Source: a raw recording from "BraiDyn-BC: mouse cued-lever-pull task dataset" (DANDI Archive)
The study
25 water-restricted, head-fixed mice were trained over 15 sessions to pull a lever with the right forelimb within 1 s of a tone and hold it for a water drop, during wide-field cortical calcium imaging. The collection asks how cortex-wide activity relates to movement and to behavioural change during learning.

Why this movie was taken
It is one of many recordings, training day 3 of 15, not chosen for its content. Awake male VGluT1-Cre::Ai162 mouse VG1-GC#105, 127 days old; GCaMP6s in excitatory neurons reports population calcium, imaged through intact skull. Left panel: blue-excited fluorescence, fixed contrast. Right panel: blue minus violet dF/F against each pixel's 25th percentile in the clip, -6.4% (black) to +31.4% (white), brighter = more active; some blood-flow signal remains on vessels. Olfactory bulbs at top, visual cortex at bottom, left hemisphere on the left. Clip 0-59.4 s, 199 frames, 9 raw frames averaged each (about 0.3 s); scale not recorded. Tones at 3.8, 14.2, 26.8 s (rewarded; water at 4.0, 14.4, 27.0 s) and 41.7 s (pull too short, no water). Lever pulls and licks also occur between tones.

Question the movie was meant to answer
Does dorsal cortical activity change around tones, pulls, licks and water, and if so where and when?

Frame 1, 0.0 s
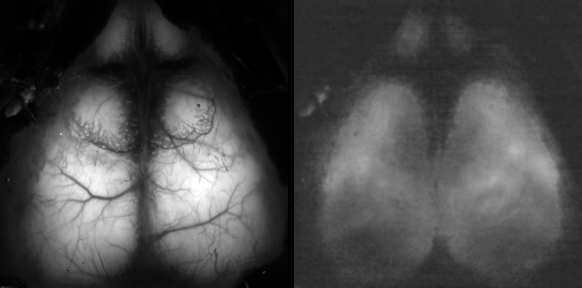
The excitatory neurons of this mouse's dorsal cortex carry GCaMP6s, so each patch of signal sums calcium entry during spiking and synaptic input across many cell bodies, dendrites and axons, weighted toward the upper layers. Both hemispheres are in view, from frontal and motor areas behind the olfactory bulbs, through somatosensory cortex, to visual cortex at the back. These areas are linked by long-range, callosal and thalamic connections, so activity often spreads widely and symmetrically. In other mouse work, anterolateral frontal cortex is needed for cued licking (PMC8285666), and left forelimb motor cortex mainly controls the right paw that pulls this lever. The experiment tests which areas respond to tone, pull, lick and water on day 3, when the association is probably still forming. GCaMP6s decays over roughly a second, so closely spaced events will blur together.

The cortex is already moderately active 3.8 s before the first tone. Anterolateral frontal and lateral somatosensory territories are raised on both sides, most strongly in the right lateral cortex, with a faint ring farther back on that side, while medial frontal and much of posterior visual cortex are quieter. No pull or lick is recorded here, but the load sensor averages 2.3 times its session mean over the first 2 s, so body movement is the likelier cause.

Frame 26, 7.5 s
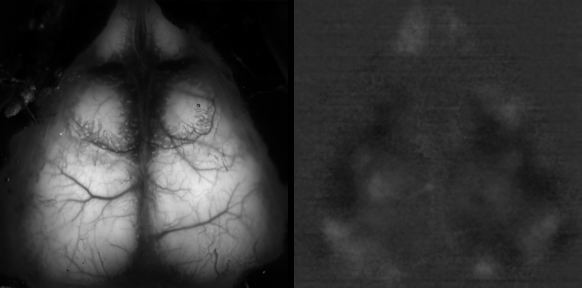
As the mouse pulls (3.9-5.5 s) and licks (4.0-5.5 s) after the first rewarded tone, excitatory populations across both hemispheres become active together, then fall nearly silent by 7.5 s. Frontal cortex peaks first, near 4.2 s, followed by lateral somatosensory cortex; by 6.0-6.3 s activity is concentrated in central somatosensory territory, strongest on the right, while medial frontal cortex is low. Touch and proprioceptive feedback from paw, mouth and posture probably drives much of this through thalamus, with callosal links helping match the hemispheres. A left-dominant response, expected if the right forepaw prevailed, is not evident; the right leads.

A similar bilateral pattern at 0.3-1.2 s, with the olfactory bulbs also raised, precedes the tone. It comes without a recorded pull or lick but with strong body movement, so this pattern is not tone-specific. From 3.0 s medial frontal cortex rises modestly while somatosensory cortex stays low and the load sensor is almost still, possibly reflecting preparation. The sharp midline signal at 4.2-5.7 s follows veins and probably reflects blood shifting with effort.

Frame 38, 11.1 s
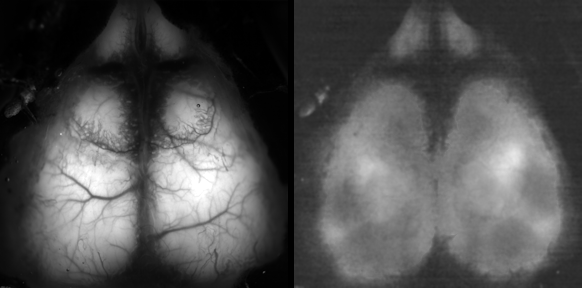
The cortex's excitatory populations go through one full burst and begin another, stronger one, with no tone in this interval but with an uncued pull and lick each time (7.6-8.0 s and 10.2-10.7 s). The first starts broadly at 7.8-8.1 s, including anterolateral frontal and lateral somatosensory cortex, narrows to central somatosensory cortex by 8.7 s, and falls almost silent by 9.9 s. The second appears at 10.5 s and by 11.1 s covers most of both hemispheres, again strongest in right lateral somatosensory cortex; visual cortex contains quieter patches.

This repeated sequence resembles the one after the first reward, so much of that response probably belongs to pulling and licking themselves, with their sensory feedback and arousal, rather than to the tone or water. Pull and lick overlap too closely to be separated here. The olfactory bulbs peak at 9.0 s as cortex fades, perhaps reflecting sniffing. Brief vein signals near both onsets probably come from blood or brain movement, not neurons.

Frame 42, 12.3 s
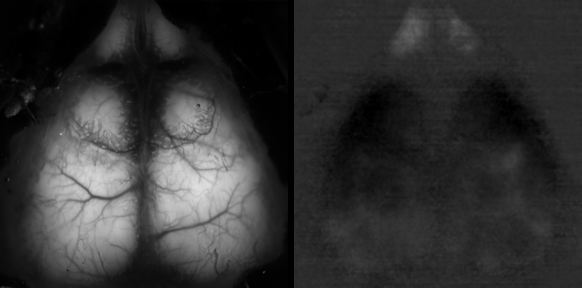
The cortex's second burst peaks at about 11.1-11.4 s, just after the 10.2-10.7 s pull and licks end, then collapses from front to back. Frontal and motor areas fade first, by 11.7 s, and the anterolateral frontal cortex drops below its usual low level by 12.0-12.3 s. Somatosensory and posterior populations outlast them, and the right somatosensory focus is among the last to fade. Frontal drive may end first while sensory feedback or recurrent activity continues behind it. The load sensor averages 2.4 times its session mean for 10-12 s and only 0.1 for 12-14 s, so the collapse fits the body coming to rest.

A quieter oval beside that focus persists through the peak, though it too is raised. If it is the barrel field, whisking is less likely to be the main driver, though borders are not mapped here.

Most of the fall takes 0.6-0.9 s, fast for GCaMP6s. In frontal cortex the uncorrected fluorescence falls as steeply, so blood absorption adds little to that undershoot and reduced firing probably dominates. The olfactory bulbs stay raised as cortex quiets, as around 9 s, suggesting separate drive, perhaps sniffing. This cortical lull begins about 2 s before the next tone.

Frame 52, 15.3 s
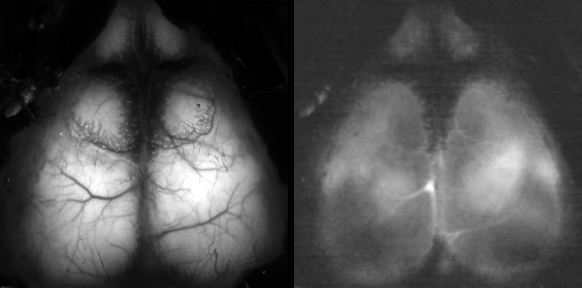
The cortex's excitatory populations reach their deepest lull at 12.9 s, as somatosensory and visual cortex follow the frontal fall, and then recruit in order. Lateral patches and frontal cortex recover first. By 13.8 s both medial frontal areas and a right lateral patch are active while central somatosensory cortex stays low.

This frontal rise precedes the 14.2 s tone, so the tone cannot have started it. It comes with no pull or lick and with the load sensor at 0.1 of its session mean, so overt movement is an unlikely cause; preparation or rising arousal fits better, as before the first tone.

As the mouse pulls and licks from 14.3 s, activity spreads across both hemispheres, strongly in anterolateral frontal and lateral somatosensory cortex by 14.7 s. By 15.3 s central and forelimb somatosensory cortex are strongest, again on the right, as medial frontal cortex weakens. Pulling and licking probably supply this sensory feedback, and because tone, pull, lick and water fall within 0.2 s their shares cannot be separated. The olfactory bulbs rise last. Vein signal appears abruptly at 14.7 s, probably from movement-related blood shifts.

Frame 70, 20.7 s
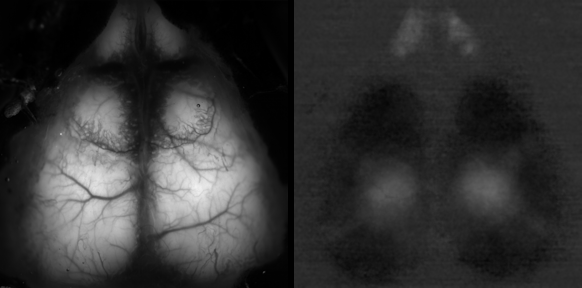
The excitatory populations complete the post-reward burst, then run an uncued one. Pulling ends at 16.0 s and licking at 15.9 s, yet activity contracts into central somatosensory cortex by 16.2 s and stays high there to 17.7 s. On the right its peak shifts from an anterolateral site to a posteromedial one by 16.8-17.1 s. By rough position this could be a move from forelimb toward hindlimb and trunk territory, as if reaching or licking gave way to a postural adjustment; the load sensor stays above average through 16-18 s. The lateral oval, possibly the barrel field, stays quieter.

Most of cortex has collapsed by 18.0 s, though the central somatosensory foci persist. Broad activity and vein signal return by 18.9 s with an uncued pull and lick (18.5-19.2 s). The foci are strong again at 19.5-19.8 s, more evenly matched across hemispheres. By 20.7 s only they remain while frontal and visual cortex undershoot, and most of that remnant comes from the correction for blood inflow, since uncorrected fluorescence is almost back to baseline. The repeat shows that a pull and lick without tone or water suffice for this sequence. The olfactory bulbs stay high through the 18.0 s lull yet are also high at 19.8 s, so they do not simply alternate with cortex.

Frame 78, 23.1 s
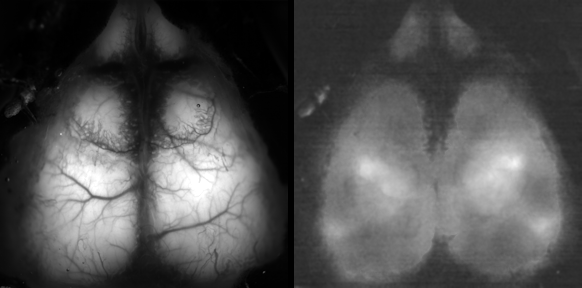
The excitatory populations reach another deep lull at 21.0 s, with the load sensor near rest, then start a burst around an uncued pull (22.3-23.4 s) and lick (22.4-22.7 s), about 4.5 s before the next tone. Frontal cortex climbs out of its undershoot by 21.6 s and is faintly raised anterolaterally by 21.9 s, with a right lateral patch, while somatosensory foci are still fading. This rise precedes the pull by about 0.4 s, without tone or recorded movement, and matches the rise before the 14.2 s tone. It may therefore prepare a self-timed movement rather than that tone specifically.

Recruitment is weak at 22.2 s, then abrupt and bilateral by 22.5-22.8 s. By 23.1 s each somatosensory cortex is active from an anterolateral peak to a posteromedial zone, probably forelimb through hindlimb and trunk territory, as the pull and whole-body movement might produce. New symmetric posterolateral foci may be auditory or lateral association cortex, perhaps responding to self-generated sound or touch. Material outside the brain also brightens, so scattered light or motion may inflate the broad rise. The olfactory bulbs fade during the lull and recover only after cortex.

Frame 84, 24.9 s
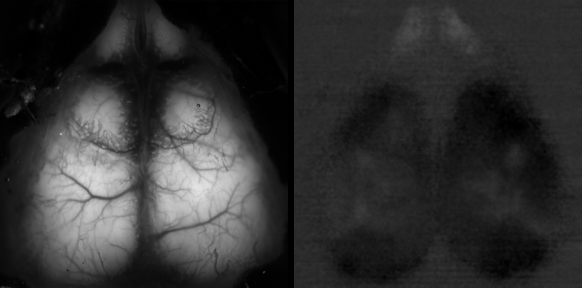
The excitatory populations finish the uncued burst, peaking near 23.4 s as the pull ends, and then shut down from front to back. Anterolateral frontal cortex has faded by 23.7 s and lies below its usual low level by 24.0 s, while somatosensory cortex is still strongly active on both sides. Visual cortex follows by 24.6-24.9 s, leaving only traces of the right somatosensory focus. This repeats the collapse after 11.4 s, so the order looks like a stable feature of these bursts: frontal drive probably ends before sensory feedback or recurrent activity does. About a third of the late somatosensory signal depends on the correction for blood inflow, but the order also holds in uncorrected fluorescence.

As the broad component fades, the posterolateral foci join central somatosensory cortex in a band curving behind the quiet lateral oval. That band, probably parietal and auditory association cortex, may integrate body and self-generated sensory signals.

The non-brain material fades with the cortex, fitting scattered light. The olfactory bulbs again outlast most of cortex, though they dim too. Bursts have peaked roughly every 4 s since 11 s, each with a pull and lick, so this pacing probably reflects how often the mouse pulls rather than a cortical rhythm.

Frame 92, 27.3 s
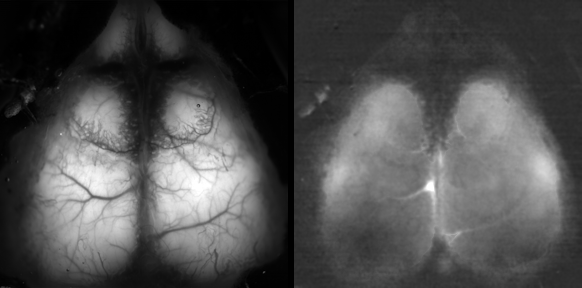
The cortex's excitatory populations pass through their lull at 25.2 s and rebuild from the front into a bilateral burst that straddles the third rewarded tone (26.8 s). Medial frontal and motor cortex and a right lateral patch are active by 25.8 s, a second before the tone and with no recorded pull or lick, so this build-up again cannot be a tone response and looks preparatory. Recruitment then jumps between 26.4 and 27.0 s, when tone, pull (26.9 s) and lick (27.0 s) could each contribute.

Central somatosensory cortex stays in its trough until 26.4 s while frontal cortex climbs. That trough overlies the sites active last in the previous burst. Fresh blood inflow is an unlikely cause, because the violet-excited reference is raised there, implying less blood rather than more; suppressed firing, exaggerated somewhat by the correction, fits better.

By 27.3 s lateral somatosensory cortex leads on both sides as the frontal poles ease. The lateral patches of 26.4-27.0 s overlap the earlier quiet oval; if it is barrel or mouth cortex, whisking or licking may mark burst onset, qualifying my earlier doubt about whisking. Vein signal surges at 27.3 s, probably with movement, while the olfactory bulbs lag.

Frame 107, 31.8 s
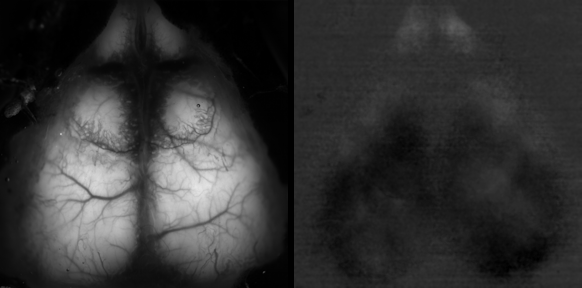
The excitatory populations carry the burst around the third reward through an ordered sweep of somatosensory cortex, then shut down. Pulling lasts until 28.3 s and licking until 28.4 s. The leading lateral territory narrows by 28.2 s as central cortex recruits, first on the right. By 28.8 s both sides are strong and the right peaks anterolaterally; by 29.1-29.4 s that peak has moved posteromedially, as after the second reward. The lateral oval is now relatively quiet, bordered behind by the posterolateral foci. Barrel or mouth input may therefore mark the onset, followed by forelimb and then hindlimb or trunk feedback, though these borders are unmapped.

Medial frontal cortex has dropped to roughly half its peak by 28.2 s but stays moderately active until 30.6 s; somatosensory cortex collapses between 30.3 and 31.2 s. At 31.8 s much of cortex undershoots, with a faint right residue. The olfactory bulbs stay raised through 31.2 s, then fade.

This peak comes about 6 s after the last. Somatosensory activity outlasts the licks by about 2 s, and licking is no longer than after the first two rewards, so it does not explain the length. A brief extra pull at 29.5 s and strong body movement (load 2.5 times its mean for 28-30 s) fit better.

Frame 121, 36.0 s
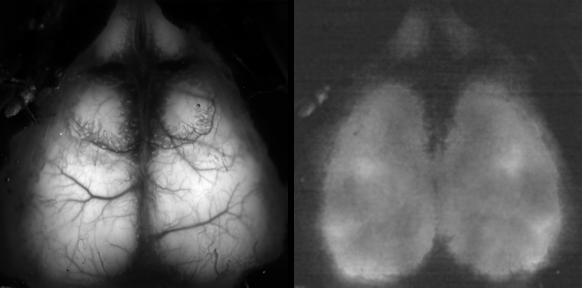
The cortex's excitatory populations run one short burst around an uncued pull (32.0-32.5 s, with a brief lick), reset, and launch a broader one around another (35.3-35.6 s), more than 5 s before the next tone. By 32.4 s anterolateral frontal and lateral cortex are raised along with right central somatosensory cortex. By 33.3 s frontal cortex is fading and activity concentrates in somatosensory foci on both sides, with moderate visual activity; by 33.9 s nearly everything is below its usual low level. This burst is much briefer than the one around the third reward, as are its pull and lick.

At 34.5 s paired troughs overlie the somatosensory sites just active. Uncorrected fluorescence is low there as well and the blood reference is near baseline, supporting local suppression over blood inflow. They partly persist at 35.4 s, while frontal and lateral cortex have already recovered, beginning before the pull. By 36.0 s both hemispheres are active, with anterolateral somatosensory, posterolateral and posterior visual cortex strongest. The load sensor is at or below average here, so arousal explains this visual involvement better than vigorous movement, though non-brain material brightens too.

The olfactory bulbs dip at 35.1-35.4 s as cortex rises, then recover, again lagging it.

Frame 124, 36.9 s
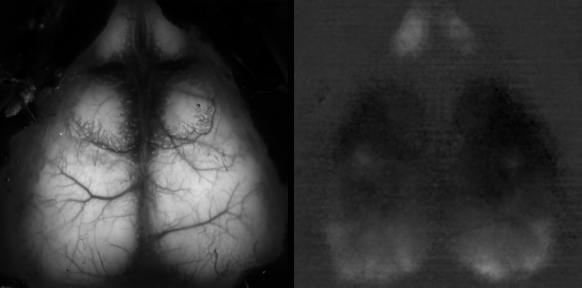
The excitatory populations shut this burst down within about 0.9 s, again from front to back, but this time visual cortex outlasts somatosensory cortex. Frontal cortex dims first at 36.3 s, while posterolateral and visual areas hold their activity. By 36.9 s frontal and central cortex lie below their usual low level, deepest on the right, and only visual and posterolateral territory stays modestly raised. In earlier bursts the central somatosensory foci persisted last and strongest; here they fade early, leaving a weak left focus rather than the usual right one. The pull and lick that began this burst lasted only 0.3 s and ended at 35.6 s, so body feedback was probably brief, while arousal, visual input or a movement-related signal kept posterior cortex active. This makes the somatosensory sweep an optional part of a burst, not a fixed sequel to frontal activation.

The frontal undershoot appears equally in uncorrected fluorescence, so it reflects falling calcium more than blood absorption. The olfactory bulbs strengthen by 36.3 s as cortex falls and remain raised, fitting separate, perhaps sniff-related drive. No tone occurs here.

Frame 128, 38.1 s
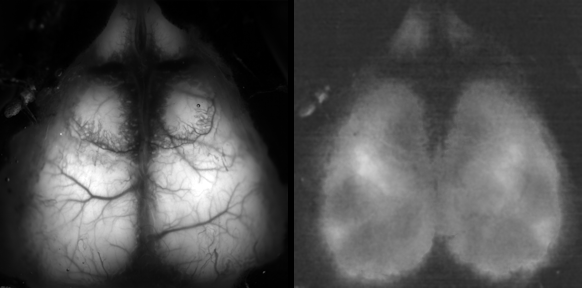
The excitatory populations bottom out at 37.2 s and then relaunch a burst around an uncued pull and lick (37.4-37.7 s), only about 2 s after the last began and 4 s before the next tone. Medial frontal and motor cortex, among the areas with the deepest undershoot, are active on both sides by 37.5 s, with a strip on the left reaching back into anterolateral somatosensory cortex. So the undershoot does not block prompt re-recruitment. By 37.8 s activity covers both hemispheres.

At 38.1 s the somatosensory focus is strongest on the left, running posteromedially from probable forelimb territory, with posterolateral foci behind the quieter lateral ovals. This reverses the usual right bias and is the pattern expected if the right forepaw supplies the feedback from this pull. But earlier pulls of the same lever were right-led, so the bias may depend instead on posture or on what the other limbs do. Non-brain material brightens again, so movement or scattered light may inflate the broad rise, though less easily the local foci.

The olfactory bulbs fade at 37.5 s and partly recover after cortex.

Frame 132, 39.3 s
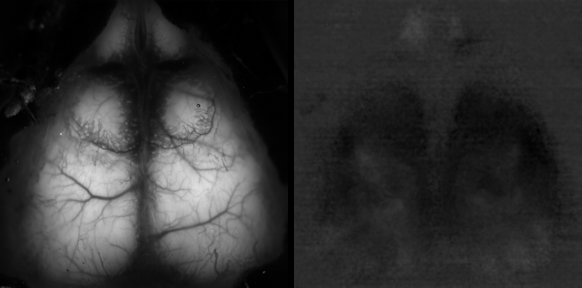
The excitatory populations end this uncued burst in about 0.9 s, again from front to back, and are in a deep lull 2.4 s before the next tone. Activity is still broad at 38.4 s, but by 38.7 s frontal and motor cortex have quieted while somatosensory foci stand out on both sides. Anterolateral frontal cortex undershoots first, at 39.0 s, and nearly all cortex is low by 39.3 s. Somatosensory cortex thus regains its late persistence, supporting the idea that the early fade at 36.9 s was a variant.

The left lead shrinks as the right anterolateral focus becomes nearly as distinct, so any right-forepaw feedback was probably brief or joined by bilateral input. Paired posteromedial foci, perhaps trunk or parietal cortex, outlast their surroundings. On the right, active tissue encircles a quieter centre that becomes a local trough, possibly from suppression or blood absorption.

The olfactory bulbs peak around 38.4 s, after cortex, and remain faintly raised.

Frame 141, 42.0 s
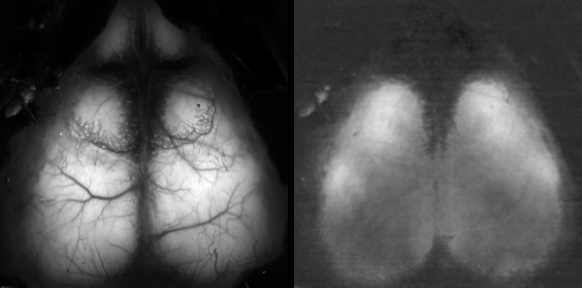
The excitatory populations pass through a long lull, then build from frontal cortex into a bilateral burst that straddles the unrewarded tone at 41.7 s. Both frontal areas lift faintly by 40.2 s while somatosensory and visual cortex are still sinking. They ramp from 41.1 s and are strong by 41.4 s, joined by lateral strips on both sides, so the tone cannot have started this build-up. No pull or lick is recorded until 41.9 s, and the load sensor averages only 0.1 of its session mean for 40-42 s, so overt movement is unlikely too. This is the clearest sign yet of frontal preparation, or of rising arousal, before a pull.

Paired troughs persist over the central somatosensory sites of the last burst. The blood reference is slightly raised there, which argues against fresh inflow and for suppressed firing, while tissue along the midline, probably retrosplenial cortex, recovers sooner.

By 42.0 s all of dorsal cortex is active, with frontal and lateral areas leading. Tone, the short pull and the licks beginning at 42.0 s may have helped this spread, but water is not needed for it. Central somatosensory cortex has filled in only moderately, as at earlier burst onsets.

The olfactory bulbs fall below their usual level from about 40 s and barely recover, perhaps because sniffing slowed.

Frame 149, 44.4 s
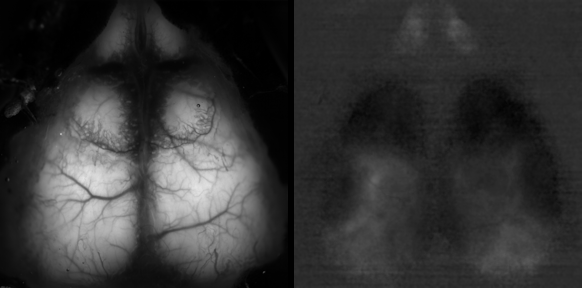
The excitatory populations carry the burst around the unrewarded tone backward through somatosensory cortex and shut it down without water. The pull at 41.9 s is brief, but the mouse still licks from 42.0 to 42.6 s, as if expecting a drop. Lateral foci on both sides, probably mouth or whisker territory, sharpen at 42.3 s. By 42.9 s, about 1.2 s after the tone, somatosensory cortex is strongest, modestly more so on the left. A short right-forepaw pull would produce that bias through crossed touch and proprioceptive feedback, although the left also led in the uncued burst at 38.1 s.

Medial frontal cortex is already dimming at 42.9 s while its anterolateral neighbour stays active, so frontal drive ends in parts. At 43.2-43.5 s the hemispheres even out, with the posterolateral band again behind quiet lateral ovals. By 44.4 s frontal and lateral cortex undershoot, leaving a left somatosensory trace and posterior visual activity.

This burst is shorter than the one around the third reward, consistent with its shorter pull and licking. The olfactory bulbs do recover after all, late, by 42.9-43.5 s, correcting my last note.

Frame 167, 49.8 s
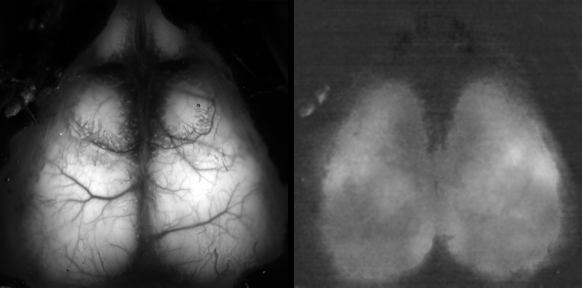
The cortex's excitatory populations run a strong uncued burst, then begin another. The first accompanies a long pull (44.9-46.1 s) with a brief lick at 45.2 s. Frontal, lateral and somatosensory cortex are all active by 45.3 s. By 46.2 s the frontal areas have faded, while somatosensory foci and especially visual cortex are strong on both sides. The load sensor is below average here, so this visual recruitment, as at 36.0 s, fits arousal better than vigorous movement, perhaps around renewed pulling after the missed reward.

The undershoot then follows the order of shutdown: anterolateral frontal cortex is deepest near 47.1 s, central somatosensory at 48.0 s and visual at 48.9-49.2 s. Each area dips after its own activity. Uncorrected frontal and somatosensory fluorescence dips too, without a matching fall in the blood reference, so local suppression fits better than delayed blood inflow.

At 48.6 s anterolateral frontal cortex flares briefly on both sides, about 0.6 s before the next pull (49.2-49.6 s). By 48.9-49.2 s frontal cortex and the lateral ovals are raised together before the full burst at 49.8 s, which is strongest in right lateral cortex. Ovals quiet at 46.2 s thus lead the next onset, supporting whisker or mouth input at burst start. The olfactory bulbs are strong at 46.2 s but remain low at 49.8 s, again lagging cortex.

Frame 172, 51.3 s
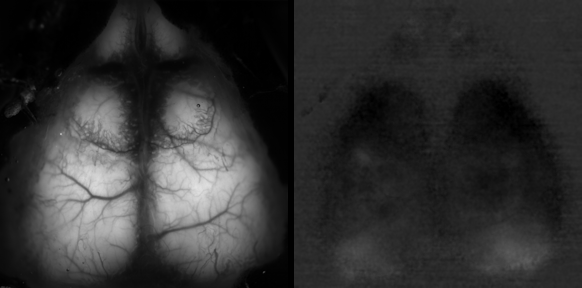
The cortex's excitatory populations peak in this uncued burst at 50.1 s, about 0.5 s after the brief pull and lick (49.2-49.6 s) end, then shut down within about 1 s. At the peak, activity is strongest in right anterolateral somatosensory cortex and extends posteromedially, probably through forelimb territory. The lever is pulled with the right forelimb, so this right lead cannot be simple crossed feedback from that paw; the other limbs, face or posture probably contribute. The lateral oval behind this focus, active at onset, is already dimming on the right and clearly quiet on both sides by 50.4 s. Whisker or mouth input may therefore end, or be suppressed, while body feedback is still strong.

Frontal cortex fades by 50.7 s and undershoots by 51.0 s, deepest anterolaterally. Somatosensory cortex follows quickly, leaving only a small left focus, although the right led at the peak. Visual cortex lasts longest, especially on the right, as at 36.9 s. Two late endings thus recur, somatosensory or visual, perhaps depending on how long body feedback outlasts arousal or visual drive.

The olfactory bulbs rise at 50.1 s, stay high as cortex fades and are quiet by 51.3 s, again trailing cortex.

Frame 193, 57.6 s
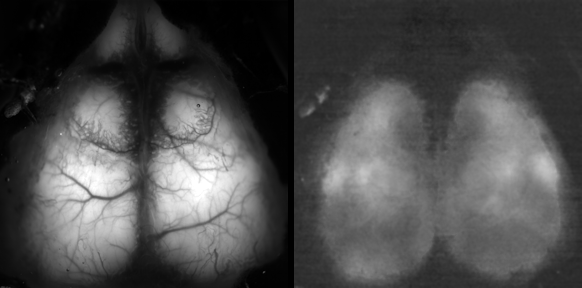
The cortex's excitatory populations reset, run another full uncued burst, and launch the next. At 52.2 s central somatosensory cortex sinks into paired troughs, deepest on the right, where activity had led at the last peak, while left medial frontal cortex, probably secondary motor cortex, and a left lateral patch rise first. Anterolateral frontal cortex follows at 52.8 s, just before an uncued pull (53.0-54.2 s) and lick (53.1 s). By 53.1-53.4 s both hemispheres are active, with anterolateral frontal and lateral cortex leading. By 54.6 s, after a short dip, central somatosensory cortex dominates around quiet lateral ovals, and visual cortex has joined.

At 55.5 s frontal cortex undershoots while visual cortex is strongest, and visual cortex alone stays raised at 56.4 s. A brief pull at 55.6 s, without licks, brings no new frontal or lateral burst, so moving the lever is not enough. Since visual cortex here outlasts even a strong somatosensory sweep, my two endings are not alternatives. Visual endings have recurred since the missed reward, perhaps from sustained arousal, though one preceded it.

Frontal cortex rises abruptly at 57.0 s as the next pull and licks begin, and at 57.6 s lateral foci, probably mouth or whisker cortex, lead again on both sides. The olfactory bulbs peak near 55.5 s, trailing cortex as before.

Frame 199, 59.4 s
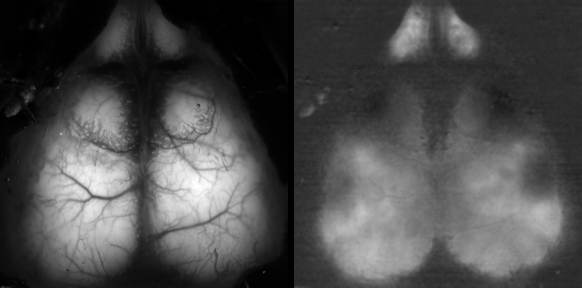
The cortex's excitatory populations complete one more uncued burst, during a long pull (57.0-58.8 s) and brief licks (57.1-57.4 s). The sweep is fast: central somatosensory cortex overtakes the lateral foci and peaks on both sides at 58.2-58.5 s, while the lateral ovals become relatively quiet. This again fits mouth or whisker input at onset, then limb and body feedback. Posterolateral and visual cortex join by 58.5-58.8 s and remain active at 59.4 s, beside fading somatosensory cortex.

Anterolateral frontal cortex shuts down from 58.5 s and dips slightly below its usual low level by 59.4 s, yet medial frontal strips, partly low at onset, stay modestly raised. At 42.9 s the medial part dimmed first, so the two frontal areas are probably driven separately. The right lateral oval fades almost to its usual low level. The olfactory bulbs climb last, strongest at 59.1-59.4 s.

Across the clip, 15 bursts began around recorded pulls with licks, 11 of them without a tone, and regional activity followed body movement closely. Movement, its preparation and arousal therefore probably dominate on day 3; any separate tone or reward contribution remains unresolved.

